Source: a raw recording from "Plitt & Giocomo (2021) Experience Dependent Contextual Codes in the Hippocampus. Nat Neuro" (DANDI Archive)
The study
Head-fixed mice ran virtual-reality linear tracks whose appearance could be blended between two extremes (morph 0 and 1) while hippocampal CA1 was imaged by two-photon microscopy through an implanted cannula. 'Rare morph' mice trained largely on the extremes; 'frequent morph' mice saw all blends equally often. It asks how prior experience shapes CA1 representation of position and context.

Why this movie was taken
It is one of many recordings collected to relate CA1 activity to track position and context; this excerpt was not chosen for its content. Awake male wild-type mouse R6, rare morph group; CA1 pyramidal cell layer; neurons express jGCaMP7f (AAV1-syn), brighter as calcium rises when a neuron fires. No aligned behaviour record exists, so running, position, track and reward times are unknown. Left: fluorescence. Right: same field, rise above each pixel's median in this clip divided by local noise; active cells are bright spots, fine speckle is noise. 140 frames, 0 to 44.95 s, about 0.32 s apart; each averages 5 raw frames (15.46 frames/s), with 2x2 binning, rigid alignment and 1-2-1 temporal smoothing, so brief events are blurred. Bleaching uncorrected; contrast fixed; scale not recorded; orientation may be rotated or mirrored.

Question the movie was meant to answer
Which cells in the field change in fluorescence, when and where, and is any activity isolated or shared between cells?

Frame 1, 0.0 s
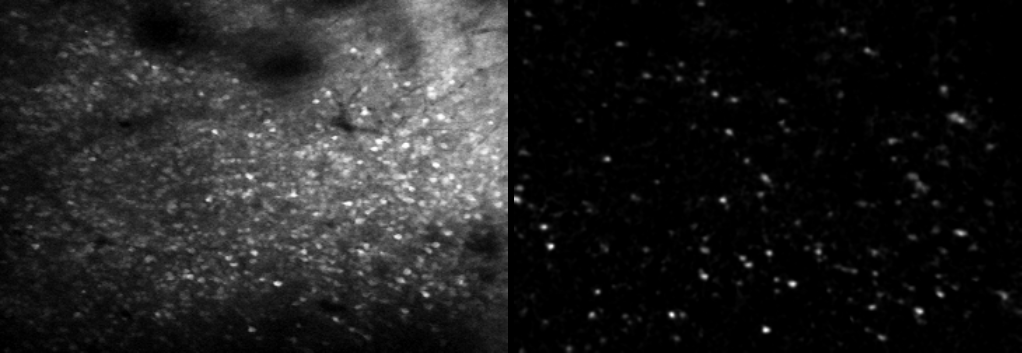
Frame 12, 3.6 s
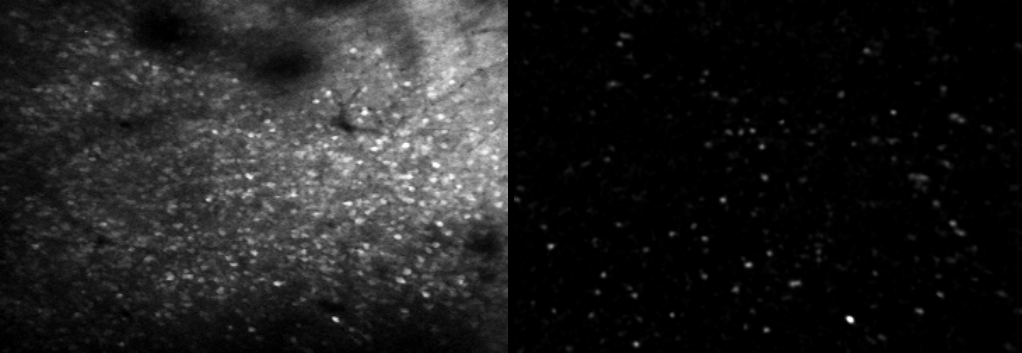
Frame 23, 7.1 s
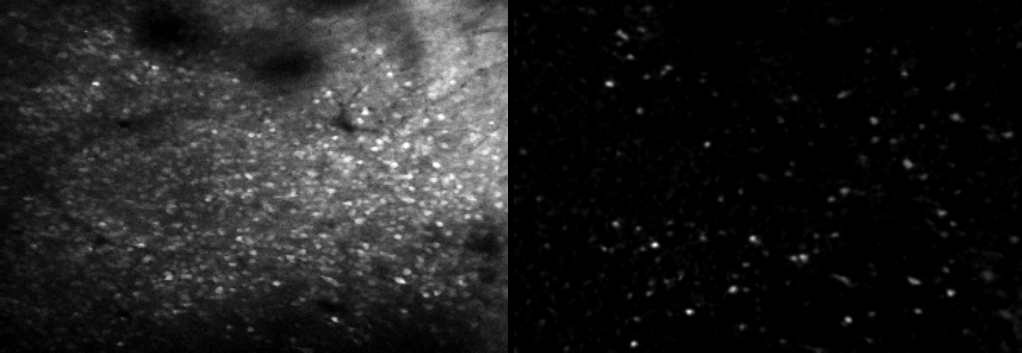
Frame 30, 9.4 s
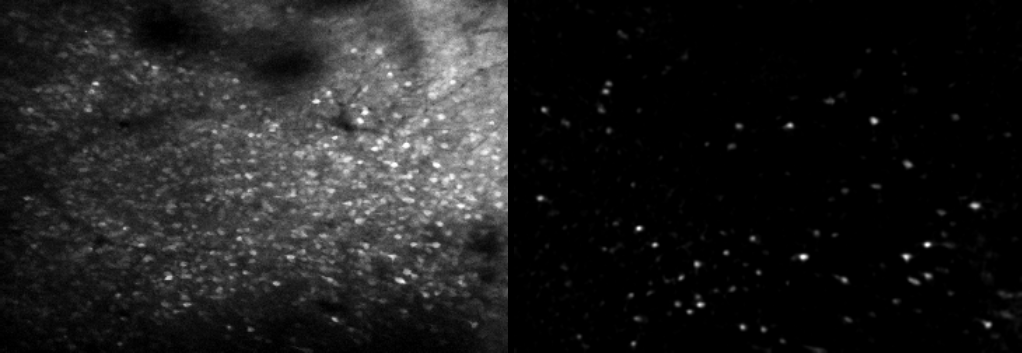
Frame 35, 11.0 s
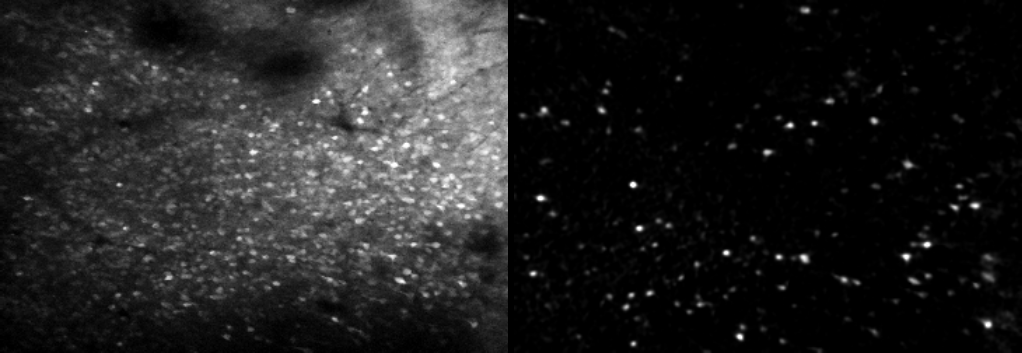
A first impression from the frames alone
The population sequence of the first 9 s returns in the last 14 s in broadly the same order. Seen: cells of the opening set (irregular lower-layer soma, stacked column, lower-margin cell), then of the 5 s set, then of the 7 to 9 s set reappear at the same places at about 32 to 36, 36 to 40 and 42 to 45 s. Between passes most are dim and other cells are active. The earlier notes report a lag near 34 s that disappears when cell identity is scrambled. Established: CA1 place cells fire in sequence along a track. Inference: a second lap is likeliest, although a trial-phase or internally generated sequence would also fit. The clip was not chosen for content and has no behaviour record, so recovering lap structure from imaging alone is useful.

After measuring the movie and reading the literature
Brain cells partly repeat their order, lap after lap
In one mouse whose position was not recorded, part of a sequence of brain-cell flashes returned about 32 to 38 seconds later, and comparison with another recording of the same cells suggests that the animal was passing the same stretch of virtual track on its next lap.

Pyramidal cells of hippocampal area CA1 fire at preferred places, so on a repeated track many should light up in the same order each lap. The first reader suspected this in a clip without a behaviour record. The order does return, but only in part of the population.

The weak points come first. The plain lag profile does not beat circular shifts of the traces, and removing slow drift and focus changes lowers its peak to 0.117. Of 466 matched cells, 38 rise strongly in both passes where 24.5 would by chance, and the very strongest risers overlap no more than chance. The early pass, compared cell by cell with another session, shows no significant order (rho 0.14, 53 cells).

What is seen: 131 of 598 cells peak inside both windows, with early and late peak times correlating at 0.58, well beyond permuted identities. Windows starting at 10-23 s give no positive order. Successive early frames match successively later frames, at lags that lengthen from 32 to about 36-38 s, so the second pass is slower. The match vanishes when sampling points move 6 pixels off the cells. Residual motion is negligible and sharpness does not cycle at this lag. Averaging and smoothing blur about 1 s and could not create it; the excerpt does limit the test to two passes.

Another recording of this mouse, 567, has position and shows the same field. Read against it, the clip runs from about 211 to 379 cm in 8 s, reaches the track-end pattern at 14-21 s and the lap-start pattern at 23-27 s, then goes from 118 cm at 29 s to 376 cm at 44.6 s. Calcium-rise matches are significant in 44 of 44 late frames but 12 of 31 early ones. The second pass is therefore placed firmly; the first rests on slower fluorescence levels and its match to the second. In 4 of 4 movies with recorded laps the strongest lag lies near the lap-start interval, although only 567 is clearly above chance and 522 marginally.

A second lap is about 90% likely. Place, path and cue coding cannot be separated, and a trial-phase sequence is not fully excluded, because this clip has no behaviour record. Whether the track's appearance changed between laps is untested: the second lap resembles 567's lap more than its own preceding one (0.47 against 0.26), but speed and the cut-off start could explain that.

Ordered place-cell activity and population-map comparison on virtual tracks are established (PMC11964937; PMC9065029). The source paper could not be opened, but position coding is its premise. What is left is a lap assignment for one unlabelled clip.

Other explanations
1. Internally generated, elapsed-time or trial-phase sequence: about 7%. For: no behaviour record; phase covaries with position on each lap. Against: the two passes run at different pace, and the late one follows 567's position-known lap in 44 of 44 frames, preceded by lap-end and lap-start patterns. Position, path and cue coding cannot be separated here.
2. Slow focus, motion or brightness cycle: about 2%. For: background shows the lag and the drift regression weakens it. Against: cell-sized specificity, negligible shifts, sharpness not recurring, ordered peaks, ordered match to another session.
3. Chance from slow calcium traces: about 1%. For: level lag peak below circular-shift null; overlap of strongest risers near chance. Against: order tests and onset null.
4. Running versus stopping alone: would give blocks rather than a diagonal, but may modulate brightness; speed in 566 is unknown.

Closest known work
Nearest opened: PMC11964937 (Learning produces an orthogonalized state machine; passages read). Same: two-photon CA1 imaging, virtual linear track, cells ordered by place field, population-vector correlation between trial types, teleportation between trials. Differs: position recorded, different task, learning across sessions.
PMC9065029 (context preserved despite drift; passages read). Same: tracked CA1 cells, map similarity across sessions and morphed environments. Differs: freely moving mice, weeks, position known.
PMC8137926 (CA1 and CA3 in new virtual environments; listing only, not opened). Same: trial-to-trial place-cell dynamics. Differs: novelty and field shifts.
PMC8893323 (source; could not be opened).
Left as new: only the lap assignment of this one unlabelled clip.

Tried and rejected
Circular-shift null on level lag profile: unsuitable, and the peak did not beat it. Cell-by-cell order of early pass against 567: failed, rho 0.14 in 53 cells. Overlap of strongest risers: not above chance at the strictest threshold. Regressing drift and focus: weakened the peak to 0.117. Matching 572 to this field: failed (0.055 against 0.047). Rigid-only registration of 567: replaced by affine fit. Full-session analysis, deconvolution and comparison with VR position, as the first reader asked: cannot be run on this excerpt without behaviour. Source paper: not open. Searches for position-free recovery of laps: no direct match, which does not prove absence.

